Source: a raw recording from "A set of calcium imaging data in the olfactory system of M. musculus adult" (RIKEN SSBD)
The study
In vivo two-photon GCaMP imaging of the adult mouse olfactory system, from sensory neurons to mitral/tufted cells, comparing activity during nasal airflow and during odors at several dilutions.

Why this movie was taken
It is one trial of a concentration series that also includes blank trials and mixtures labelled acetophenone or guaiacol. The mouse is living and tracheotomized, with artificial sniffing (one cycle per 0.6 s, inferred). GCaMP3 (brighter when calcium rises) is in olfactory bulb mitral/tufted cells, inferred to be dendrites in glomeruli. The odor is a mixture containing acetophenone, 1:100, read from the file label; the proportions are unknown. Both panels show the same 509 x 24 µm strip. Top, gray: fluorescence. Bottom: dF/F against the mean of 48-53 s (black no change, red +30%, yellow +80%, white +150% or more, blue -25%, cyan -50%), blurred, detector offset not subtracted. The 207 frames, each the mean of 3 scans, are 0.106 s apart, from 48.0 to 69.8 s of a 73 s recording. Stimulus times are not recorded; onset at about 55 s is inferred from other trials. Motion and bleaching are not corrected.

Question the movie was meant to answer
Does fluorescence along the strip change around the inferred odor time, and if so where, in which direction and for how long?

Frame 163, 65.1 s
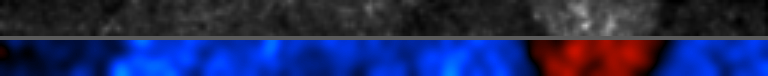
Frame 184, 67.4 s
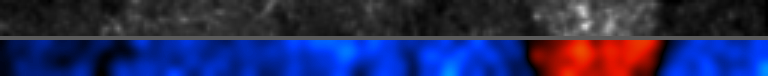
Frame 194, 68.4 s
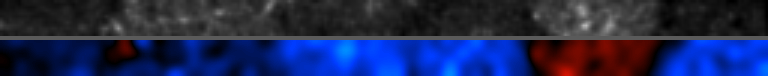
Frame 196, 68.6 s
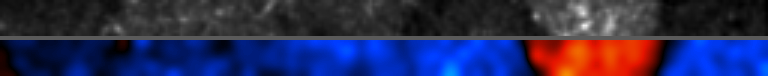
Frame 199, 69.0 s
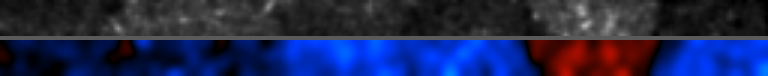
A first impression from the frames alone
Sniff bursts grow for several seconds after the odor response has ended and exceed their pre-odor size. Seen: after near silence around 62 s, bursts return from 62.7 s at about 8-12%, reach 16-18% by 65 s, 27-29% by 67.4 s and 30-35% at 68.6-69.8 s, with one smaller burst at 68.0 s. Pre-odor swings were about 4-5% either side of the mean. Inference: inhibition may wane and overshoot, airflow drive may be enhanced by odor exposure, or lingering odor may act on recovering sensory neurons. Growth over time is unusual for simple odor washout, and the blank lacks it according to the notes.

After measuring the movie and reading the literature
Late sniff bursts keep the odor's timing
After an odor ended, one relay station for smell in a mouse's brain kept pulsing with each artificial sniff, more strongly than before the odor and at the delayed moment seen during it, in all four odor trials and not in the blank, which suggests leftover odor, although odor in the nose was not measured.

Each artificial sniff makes glomeruli in this strip pulse even without odor. The first reader saw pulses in the right-hand glomerulus grow for seconds after the 1:100 acetophenone mixture ended, beyond their earlier size.

The weak part comes first. Growth appears in 1 of 4 odor trials. There its slope excludes zero (1.24 %/s, 95% 0.47 to 2.02), but not once the first two cycles are dropped (0.91 +/- 0.53). The quoted three-fold rise follows peak height, most of it a recovering mean; amplitude rises about 1.5-fold (6.1 to 9.9%). 'Silence' is one weak cycle.

The enlarged size is sound: 4 of 4 odor trials and 0 of 1 blank. Motion is tiny, saturation is absent by then, two neighbors are flat in the same frames, and a simulated constant pulse passes the three-scan averaging unchanged. The excerpt stops at 69.8 s, so the later course is unseen.

Timing helps with the cause. Clean-air and odor pulses fall at different moments of the sniff in this glomerulus. Against a clock fixed from the blank, late-odor delays are 105, 98, 132 and 144 degrees in the four trials; from 62.4 s on they are 104-124, 97-107, 114-122 and 137-142, and 0-2 in the blank. The same test finds the opposite: the leftmost glomerulus returns to clean-air timing in 3 of 4 trials. Signal size does not explain the delay, since that glomerulus reaches 51% with 3 degrees of shift. An enhanced response to plain airflow is therefore unlikely here.

The reading I favor is lingering odor, with recovery from adaptation or inhibition adding the growth at 1:100. The cause is untested: no odor was measured in the nose and no sensory axons were imaged. Several measurements are awkward for it. The delay drifts within the odor pulse (52 to 105 degrees at 1:100). At the end of the guaiacol 1:8100 trial, timing stays shifted although amplitude is back near baseline. One other glomerulus also regrows off its clean-air timing at 1:100. The leftmost glomerulus overshoots 1.2- to 4-fold at clean-air timing in 3 of 4 trials, so rebound without odor timing occurs in this field and is unexplained.

The nearest paper opened blames small post-odor transients on incomplete odor clearance. What remains new is persistence with near-odor timing for at least 8 s, in one glomerulus of one mouse. Receptor silencing is a possible recovery step, but wild-type neurons recovered swiftly in that study. The probable source paper could not be read, so its figures may show this. The finding is a real, mostly expected after-response.

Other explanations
1. Airflow drive enhanced in G5: about 7%. For: bursts follow sniffs and exceed pre-odor size. Against: timing 97-142 deg later than clean-air bursts in 4 of 4 odor trials.
2. Waning inhibition with overshoot alone, no odor: about 10%. For: G2 regrows in the same seconds (0.8 to 8.1%), and G1 overshoots at clean-air timing in 3 of 4 odor trials (12.7 to 51.4, 18.9 to 23.1, 20.0 to 33.7%). Against for G5: the odor-like delay. Altered inhibition could itself shift timing, and this was not tested.
3. Sensory or circuit after-response without odor molecules: about 15%. For: fits the timing equally well, and timing stays shifted when amplitude is back near baseline (Gua 1:8100). Against: clearance tails are reported in print, so it is not the simpler reading.
4. Large signals or calcium kinetics delay phase: low. G2 goes from 14.3 to about 35% with at most 15 deg change during odor, and G1 reaches 51% at 3 deg.
5. Motion, bleaching, averaging, excerpting or display scaling: about 3%. Checks. The excerpt ends at 69.8 s, so the later course is unseen.

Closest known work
Nearest: PMC6597857 (opened at passages), two-photon imaging with artificial inhalation. It says small transients right after odor 'likely reflect incomplete clearance of odorants from in front of, or inside, the nasal cavity'. Same: sniff-linked post-odor responses blamed on residual odor. Left as new: bursts outlasting odor by at least 8 s with near-odor timing, and growth in 1 of 4 trials.
PMC7198493 (passages): strong cAMP drive can silence olfactory receptor neurons by depolarization, with delayed recovery mainly in OMP-deficient cells or with PDE inhibition; wild-type cells recovered swiftly, which weakens it as the mechanism here.
PMC4585128 (passages): habituation after 30 s odor is peripheral and recovers over minutes; opposite sign to enlarged bursts, and slower.
PMC3578271 (passages): OFF responses of juxtaglomerular cells are transients at offset, not sniff-locked bursts.
PMC13116878 (passages): cites airflow-driven glomerular activity and Iwata 2017; no post-odor burst result in the passages read.
PMC4672005 (passages): adaptation and intensity in mitral/tufted cells; it cites a paper on an 'odor afterimage', not opened.
PMC7335155 (opened): the words searched gave no match.

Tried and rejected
Peak height as burst size: rejected, since it mixes mean with amplitude and aliases. Frequencies estimated per movie: replaced. G2 as the same-trial clock: replaced for the main trial, because G2 is only 0.8% there at 62.4-66 s (phase error about 36 deg at 62.5-65 s); a check uses a fixed clock from the blank. It assumes that the sniff rate is equal in all trials, and G2's residual shift of up to 21 deg bounds the error. The a check error on the slope assumed independent residuals; the block bootstrap in a check is wider but still excludes zero, until the first two cycles are dropped. Absolute brightness across movies: not used, since contrast appears set per movie (inference). Gray-panel percentages run about twice the color-panel ones, so only trends and ratios are used. Odor-period phases were not used where modulation had collapsed. Ten literature searches found no report of growing post-odor sniff bursts with odor-like timing.

